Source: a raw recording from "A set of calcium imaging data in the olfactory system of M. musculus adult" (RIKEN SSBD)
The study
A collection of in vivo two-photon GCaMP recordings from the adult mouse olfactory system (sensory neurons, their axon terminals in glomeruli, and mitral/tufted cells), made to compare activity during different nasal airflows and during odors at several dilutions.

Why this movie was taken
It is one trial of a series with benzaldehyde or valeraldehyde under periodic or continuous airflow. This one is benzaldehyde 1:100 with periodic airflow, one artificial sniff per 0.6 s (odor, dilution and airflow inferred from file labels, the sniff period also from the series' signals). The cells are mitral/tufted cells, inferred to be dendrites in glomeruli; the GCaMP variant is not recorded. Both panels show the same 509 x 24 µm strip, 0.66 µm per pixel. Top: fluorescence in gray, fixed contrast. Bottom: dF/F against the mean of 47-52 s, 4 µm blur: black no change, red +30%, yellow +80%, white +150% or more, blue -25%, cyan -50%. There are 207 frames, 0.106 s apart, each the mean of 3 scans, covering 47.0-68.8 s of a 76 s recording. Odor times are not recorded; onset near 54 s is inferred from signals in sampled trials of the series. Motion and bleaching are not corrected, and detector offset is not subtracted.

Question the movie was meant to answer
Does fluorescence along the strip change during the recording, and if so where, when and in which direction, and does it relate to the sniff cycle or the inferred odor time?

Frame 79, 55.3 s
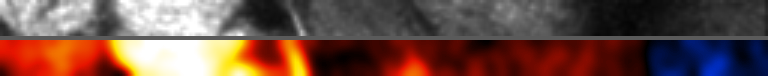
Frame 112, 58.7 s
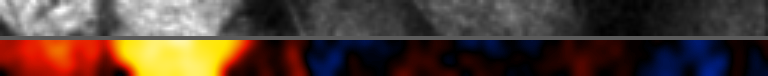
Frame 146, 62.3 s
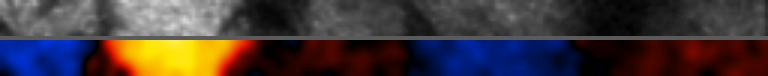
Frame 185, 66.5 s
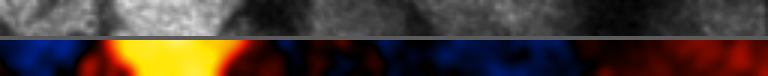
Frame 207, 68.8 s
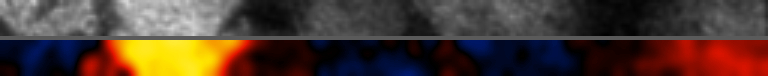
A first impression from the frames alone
Two different kinds of rebound: baseline shift in the third, gain change in the fifth. Seen: after 60.7 s the third stays raised across successive sampled sniff phases (61.3-65.0 s) and then fades to near its mean, while the fifth alternates between strong rises and near or below its mean. Notes: the third's troughs rose above its mean at first, whereas the fifth's trough stays near -11% while its peak remains about twice the pre-odor size at 68.8 s. Inference: the third looks like an added, decaying excitation or off-response. The fifth looks like stronger coupling to each sniff that lasts at least 8 s, as release of presynaptic inhibition or recovery of sensory drive might produce. The notes treat both as one rebound; separate mechanisms are possible.

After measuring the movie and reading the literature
Third glomerulus shifts sniff timing, not only baseline
After benzaldehyde ends, one glomerulus of the mouse olfactory bulb brightens and for a few seconds also changes the moment in each sniff when it peaks, while another responds more strongly to each sniff for longer, so 'baseline shift versus gain change' describes only part of the difference.

Limits first: cause is untested. There are no sensory terminals, drugs, airflow or odor traces, all movies appear to show one field, and each condition has two trials.

When benzaldehyde ends, two glomeruli in this strip become more active. The first reader described an added, decaying baseline in the third and a stronger response to each sniff in the fifth. The envelopes agree in 2 of 2 trials: peak and trough of the third rise together and fade in about 8 s; the fifth's rhythm is 1.7 and 2.0 times its earlier size and still 1.3 and 1.5 times at the end. One detail misleads: the fifth's trough was -16% before odor, so -11% is a rise, and its mean rises too.

Envelopes ignore timing. Before odor the third peaks about 122 degrees away from the fifth. After benzaldehyde this difference shrinks by 61 and 70 degrees and then largely returns. A baseline shift cannot do that, and it fits poorly.

What causes the rotation is open. Subtracting the pre-odor rhythm leaves, at 0.5-3 s, a similar sniff-timed waveform in both glomeruli. That suggests one shared excitation, partly hidden in the third by its own rhythm. Three results weaken this. Turning the third's own rhythm by 51 or 58 degrees fits equally well. The match in phase and size depends on the assumed clock and baseline. Later the added rhythm drifts away, and the third's own damped rhythm fits better. Within the fifth, gain and an in-phase addition are the same fit.

Partly separate processes remain likely. The third keeps about 20% of its mean rise by 5.5-8 s, the fifth 50-60%. After valeraldehyde the fifth is enhanced in 2 of 2 trials and the third's early baseline in 0 of 2. Under continuous airflow the third still shows a decaying elevation in 2 of 2; the fifth shows a small, flat one with a weak remaining modulation. So most, not all, of the fifth's change appears only with sniff pulses.

Motion, brightness and frame averaging are poor explanations. A change in airflow is unlikely but unmeasured; the fourth glomerulus's rhythm does grow after benzaldehyde, though not after valeraldehyde. Residual benzaldehyde remains possible for the third.

Post-odor rebound in mouse glomeruli is published (PMC13066794). What may be new is the sniff-phase rotation, but the probable source paper, Iwata et al. 2017, concerns sniff phase and could not be read. A decisive test would deliver clean sniffs at a changed rate or phase after odor, with airflow recorded, in more fields.

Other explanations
1. First reader: pure additive shift in G3, gain in G5. For: G3 peak and trough rise equally at first; G5 peak-to-peak x1.7-2.0; different decay. Against: G3's phase rotation and poor add-only fit. About 0.15 as stated for G3. For G5, gain about a floor below the trough is not excluded and cannot be told from an in-phase addition (same fit).
2. G3's own rhythm moves in phase at fixed amplitude on a raised baseline, because excitation changes spike timing. Fits as well as shared superposition with the first sniffs excluded. About 0.45.
3. Residual benzaldehyde, pulsed by sniffs and tonic in continuous flow. For: G2 stays +0.6 to +0.9, G3 stays up under continuous flow. Against, for G5: enhanced after valeraldehyde when G2 is back to baseline by 5.5-8 s. About 0.3 for G3, 0.15 for G5.
4. Stronger airflow after the odor valve closes. Against: G4's rhythm does not grow after valeraldehyde and G3's is about unchanged (ratio 1.0-1.2 in the first 5 s). For: G4's rhythm does grow after benzaldehyde (0.032 to 0.051). About 0.1; flow not recorded.
5. Release of presynaptic inhibition or recovery of sensory drive in G5: not testable here.
6. Motion, bleaching, brightness, scattered light: shift 0.1 um or less, opposite changes in adjacent glomeruli, near zero in the dark gap. About 0.02; axial motion not directly measured.

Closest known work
- Nearest opened: PMC13066794 (passages). Mouse mitral/tufted glomerular dendrites, 5 s odors, two-photon; OFF responses anticorrelated with ON, rebound excitation of glomeruli, lasting after offset. Same: post-odor rebound in glomeruli. Differs: awake mice, population vectors; no sniff-phase or additive/gain analysis in the passages read. Left as possibly new: a reversible sniff-phase rotation accompanying one glomerulus's rebound.
- PMC6397952 (passages): mitral/tufted cells selective for concentration decrements. Differs: spikes, concentration steps.
- PMC3578271 (passages): OFF responses in juxtaglomerular neurons; other cell class.
- PMC3610170 (passages): additive versus divisive normalisation of trial variability; offset responses from sniff bursts. Differs: sniffing was free.
- PMC7378796 (passages): sniff-locked phases of glomeruli and projection neurons.
- PMC12506969 (passages): airflow coding; cites Iwata 2017 for glomerulus-specific oscillation and phase coding.
- PMC5719977 (opened): no match for offset/rebound terms.
- Iwata et al. 2017, Neuron: not opened, no copy found.

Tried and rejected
- My first conclusion, that the same waveform is added in both glomeruli, was narrowed after a check: phase rotation at fixed amplitude fits G3 equally well, and the match is clock-sensitive and short-lived.
- Driven by the first off-transient only? No: with the first two sniffs dropped (1.3-3.1 s) G3's added rhythm is still within 8 and 14 deg of G5's rhythm.
- Other glomeruli as controls: the added rhythm is -98 to -132 deg from G5's in G1 and G2 and +44 to +66 deg in G4 in early windows, so alignment is not general; with two trials no formal significance is claimed.
- Joint exponential fits: parameters unconstrained. Quantile regression gave an additive share of 0.97-0.99 for G3 but ignores phase.
- First colour decoding had a wrong blue anchor (LUT error 33), corrected in a check.
- Held-out pre-odor check: the template reduces sd from 0.057 to 0.022 (G3) and 0.117 to 0.015 (G5).
- Raw-data averaging: each frame averages 3 scans, about 5.6 frames per sniff. This lowers amplitude and blurs the second harmonic but acts alike before and after odor, so it should not create a phase change between two glomeruli (inference). dF/F scaling and blur: the added components are also seen in the linearised gray panel in absolute units. The excerpt ends at 68.8 s, so full recovery of G5 is not seen.

